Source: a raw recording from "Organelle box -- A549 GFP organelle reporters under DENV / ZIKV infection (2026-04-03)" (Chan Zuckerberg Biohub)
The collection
Live A549 human lung adenocarcinoma cells, each well carrying one GFP-tagged organelle marker, were imaged in 3D every 6 h on a spinning-disk confocal, either uninfected (two wells) or after Dengue or Zika virus was added. It pairs organelle reporters with label-free phase across these conditions. With this marker there are 9 Zika fields (well D6), 9 Dengue fields (C6) and 17 uninfected fields (A6, B6).

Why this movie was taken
It is one field of the Zika well, not chosen for what it shows. Left panel: GFP-tagged MAP1LC3B, a marker for autophagosomes, as a maximum projection that may not span the whole cell depth, shown with gamma 0.7 and fixed contrast; the brightest parts can saturate. Right panel: label-free phase of the same field, one plane. Scale 0.352 µm per pixel. There are only 4 frames, at 0, 6, 12 and 18 h after the first; filming began a few hours after virus was added, exact delay and dose not given. No channel reports which cells are infected. Cells can move, divide or detach unseen between frames. Bleaching, drift and focus are uncorrected, and fields of one well may overlap and are not independent replicates.

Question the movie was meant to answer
Do the distribution and brightness of the MAP1LC3B signal, and the shape and number of the cells, change over 18 h in the Zika virus well, and if so, how do they compare with the uninfected wells?

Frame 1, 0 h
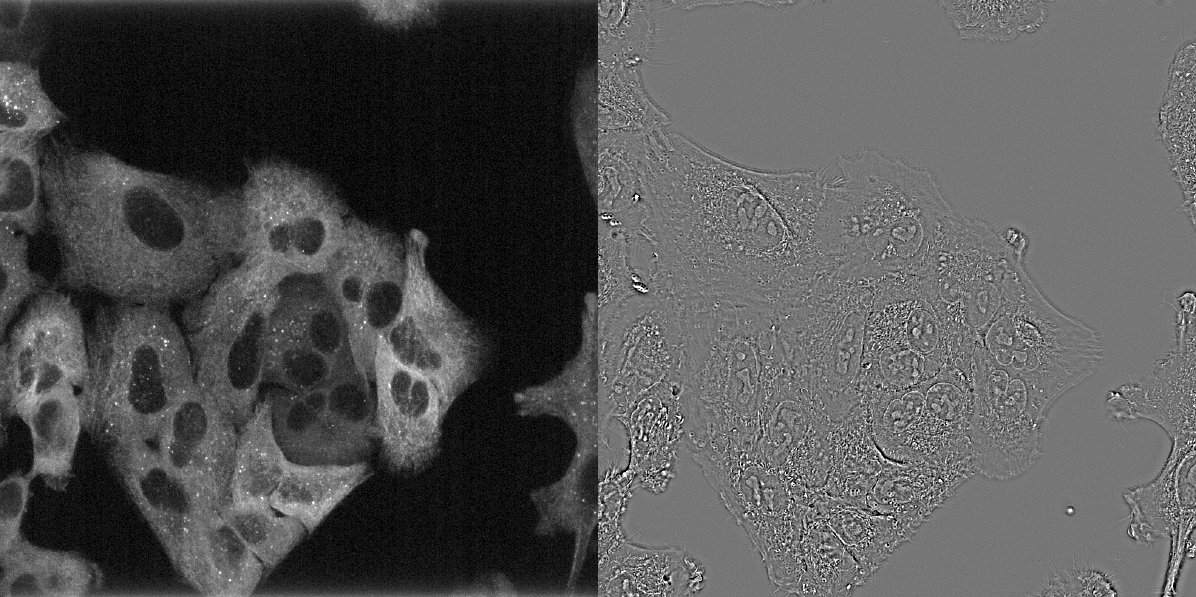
These A549 cells are adherent lung epithelial cancer cells carrying GFP-MAP1LC3B. Most LC3B is normally soluble; when autophagy starts, the cell couples it to phosphatidylethanolamine on growing autophagosome membranes, so diffuse signal gathers into puncta. Puncta last until autophagosomes fuse with lysosomes, so their number reflects formation and clearance together. In other work, Zika virus remodels the ER into replication sites and can both induce and exploit autophagy. The experiment asks whether LC3B and cell health change over 18 h, though nothing here identifies infected cells.

A few hours after virus addition, the cells look healthy: they form spread, cohesive islands with thin, spiky free margins, and phase shows intact nuclei with clear nucleoli. LC3B is mostly diffuse in the cytoplasm and low in nuclei, with small scattered puncta in many cells, consistent with low, probably basal autophagy. Puncta lying over nuclei probably sit above or below them in the projection. A faint fibrous texture may be LC3B associated with microtubules, which it is known to bind. Neighbours differ in diffuse brightness, likely from unequal reporter expression or cell thickness. Several cells appear to have paired or lobed nuclei, common in this cancer line and no evidence of infection.

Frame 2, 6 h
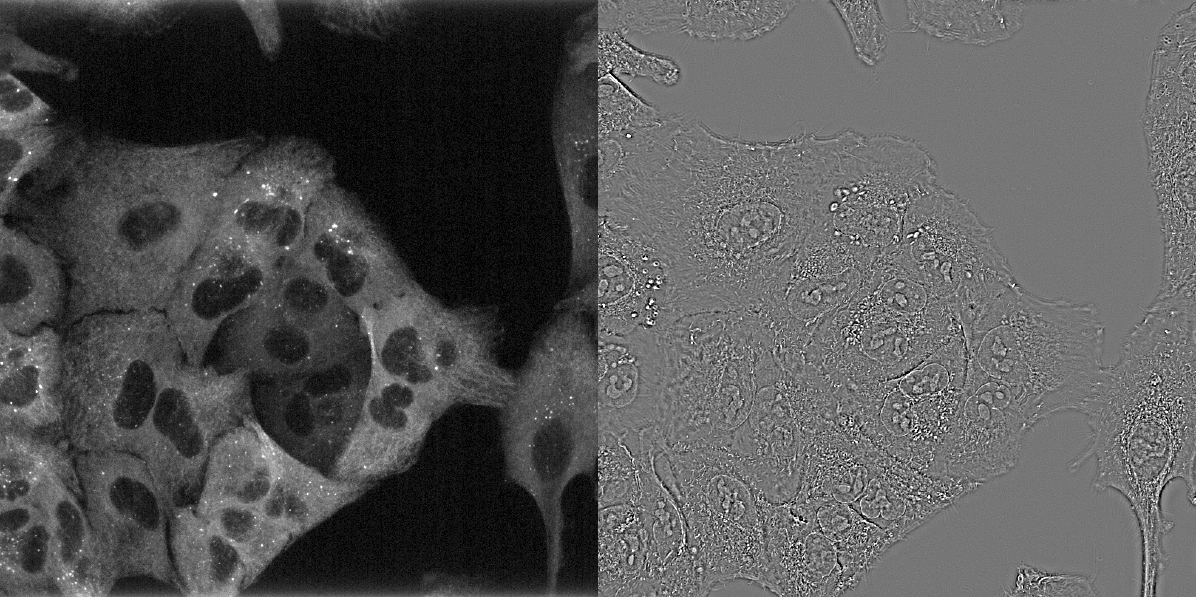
The cells remain attached and spread, and the island has become tighter: cells have closed the open gaps on its lower left side, and its spiky tip now reaches the elongated neighbour. This is ordinary A549 motility. I see no rounding or obvious loss of cells.

LC3B changes unevenly. Several cells, especially near the island's upper free edge, now carry larger, brighter puncta clustered beside the nucleus, while many neighbours keep a diffuse pool with fine specks. More autophagosomes may be forming there, or slower lysosomal fusion may be letting them build up; transport along microtubules toward the cell centre would explain the clustering.

Phase shows round, refractile bodies in the upper-edge cell and in one on the left. The first also has bright puncta, but the second has few, so these bodies are probably not simply autophagosomes; lipid droplets or swollen endolysosomes are possible. Zika could contribute, but crowding, stress or basal fluctuation could too, and only the uninfected wells can separate these.

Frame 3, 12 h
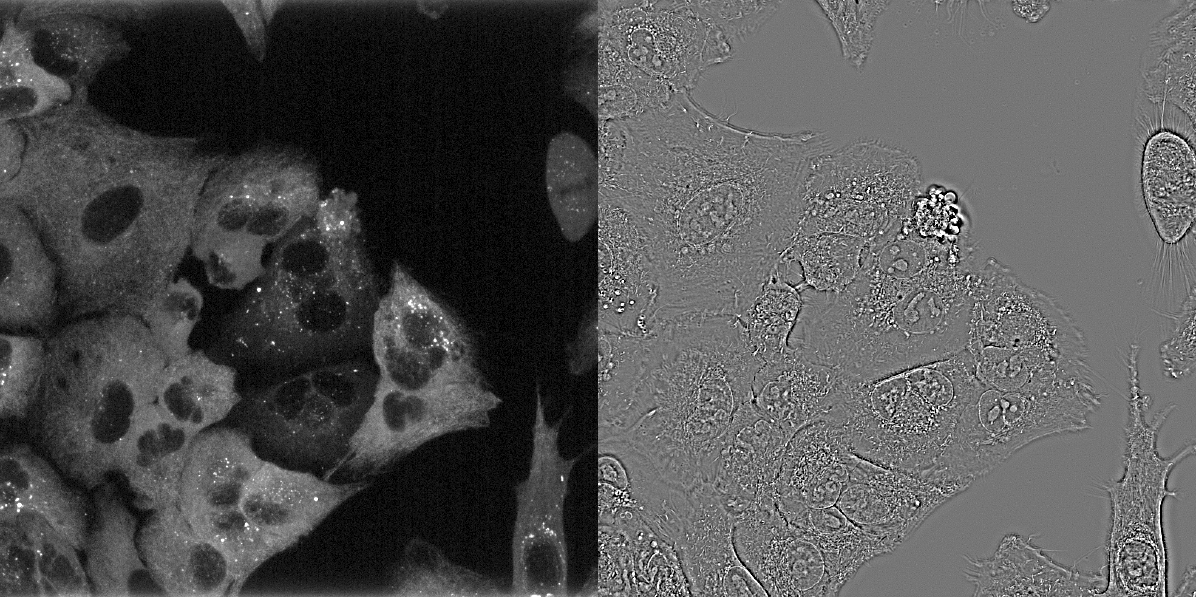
The island is loosening, some of its cells have probably divided, and LC3B puncta are spreading to more cells. The tip cells have pulled away from the elongated neighbour, by ordinary motility or weakening adhesion. The neighbour and the tip now carry puncta clustered beside nuclei. The dim, binucleate upper central cell has far more bright puncta than at 6 h, while its diffuse pool has fallen by about a third. LC3 may be moving from cytosol to membranes, but thinning as the cell spreads would also dim the pool and expose puncta.

At the upper free edge, a compact cluster of refractile, bleb-like bodies with bright LC3B has appeared, probably a dying cell. The vacuole-bearing cell with lobed nuclei survives beside it. The second punctate edge cell seen at 6 h has left that place: it either died here or moved into the tip.

To the right, a cell has rounded into an oval held by retraction fibres. An LC3-poor band crosses its short axis, as expected if a metaphase plate excludes the reporter, so this is probably mitosis rather than death. In the left centre, two large-nucleus cells are replaced by two pairs of small cells with irregular, lobed nuclei, probably new daughters. None of this establishes infection; one probable death could be background loss.

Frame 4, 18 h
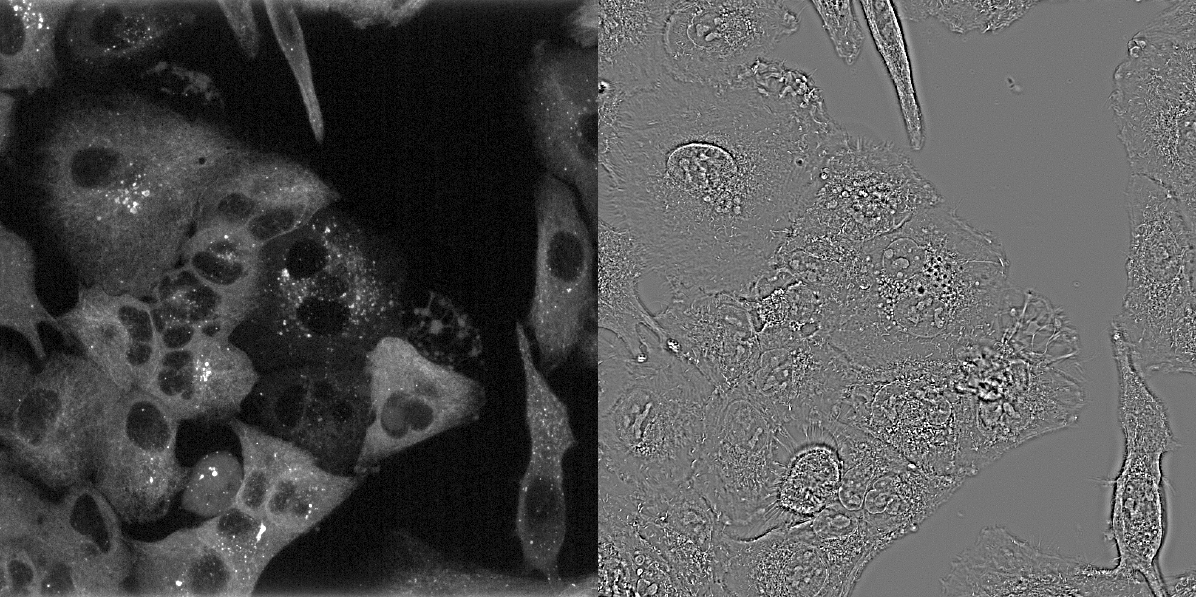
LC3B is now gathering into larger juxtanuclear clusters in some cells while others clear theirs. The large upper-left cell, almost diffuse at 12 h, has a patch of big, partly ring-like puncta, up to about 2 µm across, beside its nucleus, where phase is coarsely granular. One lobed-nucleus cell and the dim central cell also show stronger clusters; the dim cell's bright puncta have about doubled since 12 h. Autophagosomes or LC3-decorated endolysosomes probably accumulate there. Zika remodelling could do this, but uninfected cells of this line also build bright juxtanuclear clusters over the same hours, so the clusters alone are not a sign of infection. The elongated neighbour has lost most of its cluster, so the response is neither uniform nor necessarily irreversible.

Only one of the tip's three nuclear profiles remains. A dim, vacuolated remnant marks the upper, punctate cell's place, and crumpled material lying over the survivor has no matching LC3B signal; death with loss of soluble reporter is likely, although displaced debris is possible. A similar dim, blebby patch lies above the island. Below, another cell has rounded up without a nuclear void, perhaps for mitosis. The oval cell's site now holds two abutting flat cells, consistent with completed division, though division was not seen. The probable daughters in the centre pack together, their nuclei still lobed.

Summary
A549 cells keep most LC3B soluble and attach it to autophagosome membranes when autophagy starts. Puncta therefore reflect the balance between autophagosome formation and lysosomal clearance. At 0 h the cells form a cohesive island, with LC3B largely diffuse plus small scattered specks. By 6 h several cells near the free edge have brighter puncta beside their nuclei, and some cells contain refractile bodies. By 12 h juxtanuclear puncta appear in the tip cells, the dim central cell and the elongated neighbour. A compact blebbed body, probably a dying cell, lies at the upper edge; one rounded cell carries an LC3-poor band like a metaphase plate; and two pairs of small cells with lobed nuclei look like new daughters. By 18 h the large upper-left cell has a coarse, partly ring-like cluster and the dim central cell is strongly punctate, while the elongated cell, if it is the same one, has largely lost its cluster. A vacuolated remnant at the tip suggests another death, two flat cells lie where the oval cell was, and another cell has rounded. Most cells remain spread and attached.

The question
LC3B changes, but nothing here is specific to the Zika well. In a minority of cells it moves from fine specks (0 h) to juxtanuclear puncta (6 and 12 h) and larger clusters (18 h). Bright puncta grow from about 1.6 to 2.8% of the LC3B signal, partly because diffuse signal falls; their number per area does not rise. Another Zika field goes from 1.7 to 2.5%. Two of four uninfected fields also rise by about half (1.1 to 1.6% and 2.3 to 3.4%) and two fall, so the ranges overlap, and uninfected cells build clusters just as bright.

Median diffuse brightness falls by about a fifth to a quarter in this field. It changes by less than 10% in the other Zika field and by about 10% or less, up or down, in the uninfected ones, so bleaching alone is an unlikely cause. The fall is not uniform: the tip cell brightens.

Most cells keep a spread shape. Cell-covered area grows little here (from a bit over half to under two-thirds of the field), whereas every uninfected field fills to about 90% or more; the other Zika field fills similarly, so this lag may be local. Probable deaths and roundings occur, and blebbed bodies and rounded cells appear in uninfected fields too. I made no reliable cell count. One lasting limit is that infection is unmarked; another is that I compared two fields of one Zika well with four uninfected fields from two wells. In other work wild-type A549 kept normal confluency for six days after low-dose Zika [PMC7349056], so few deaths by 18 h would not exclude infection.

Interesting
1. The upper-left cell's ring-like LC3B puncta (18 h) could be large autophagosomes or LC3 conjugated to single-membrane, swollen endolysosomes. Zika replication vesicles also gather on one side of the nucleus in infected A549 cells by 24 h [PMC13288479], but one-sided LC3B clusters form in uninfected cells too. The clustering is clear; its identity is uncertain. dsRNA and lysosomal markers, electron microscopy and cells lacking FIP200 or ATG16L1's WD40 domain [PMC5813257] would separate these; bafilomycin with a tandem LC3 reporter would test canonical flux.

2. The dim central cell combines rising puncta and a diffuse pool that falls by about half over 18 h with dark, vacuole-like bodies around its nuclei in phase (18 h). Zika causes ER-derived vacuolation in other cells [PMC6971992], but a dim, punctate uninfected cell carries the same dark bodies from 0 to 18 h, so lipid droplets or ordinary vacuoles are at least as likely. Confidence in a viral cause is low. Envelope or dsRNA staining with lipid and ER markers would test this.

3. Lobed or multiple nuclei appear at every time, in uninfected wells as well, so they are A549 background rather than a viral sign. Here two of the central clusters arise between 6 and 12 h where large, smoother nuclei had been, which suggests irregular nuclear reassembly after division. Confidence is moderate. DNA and lamin labels with frequent imaging would decide.

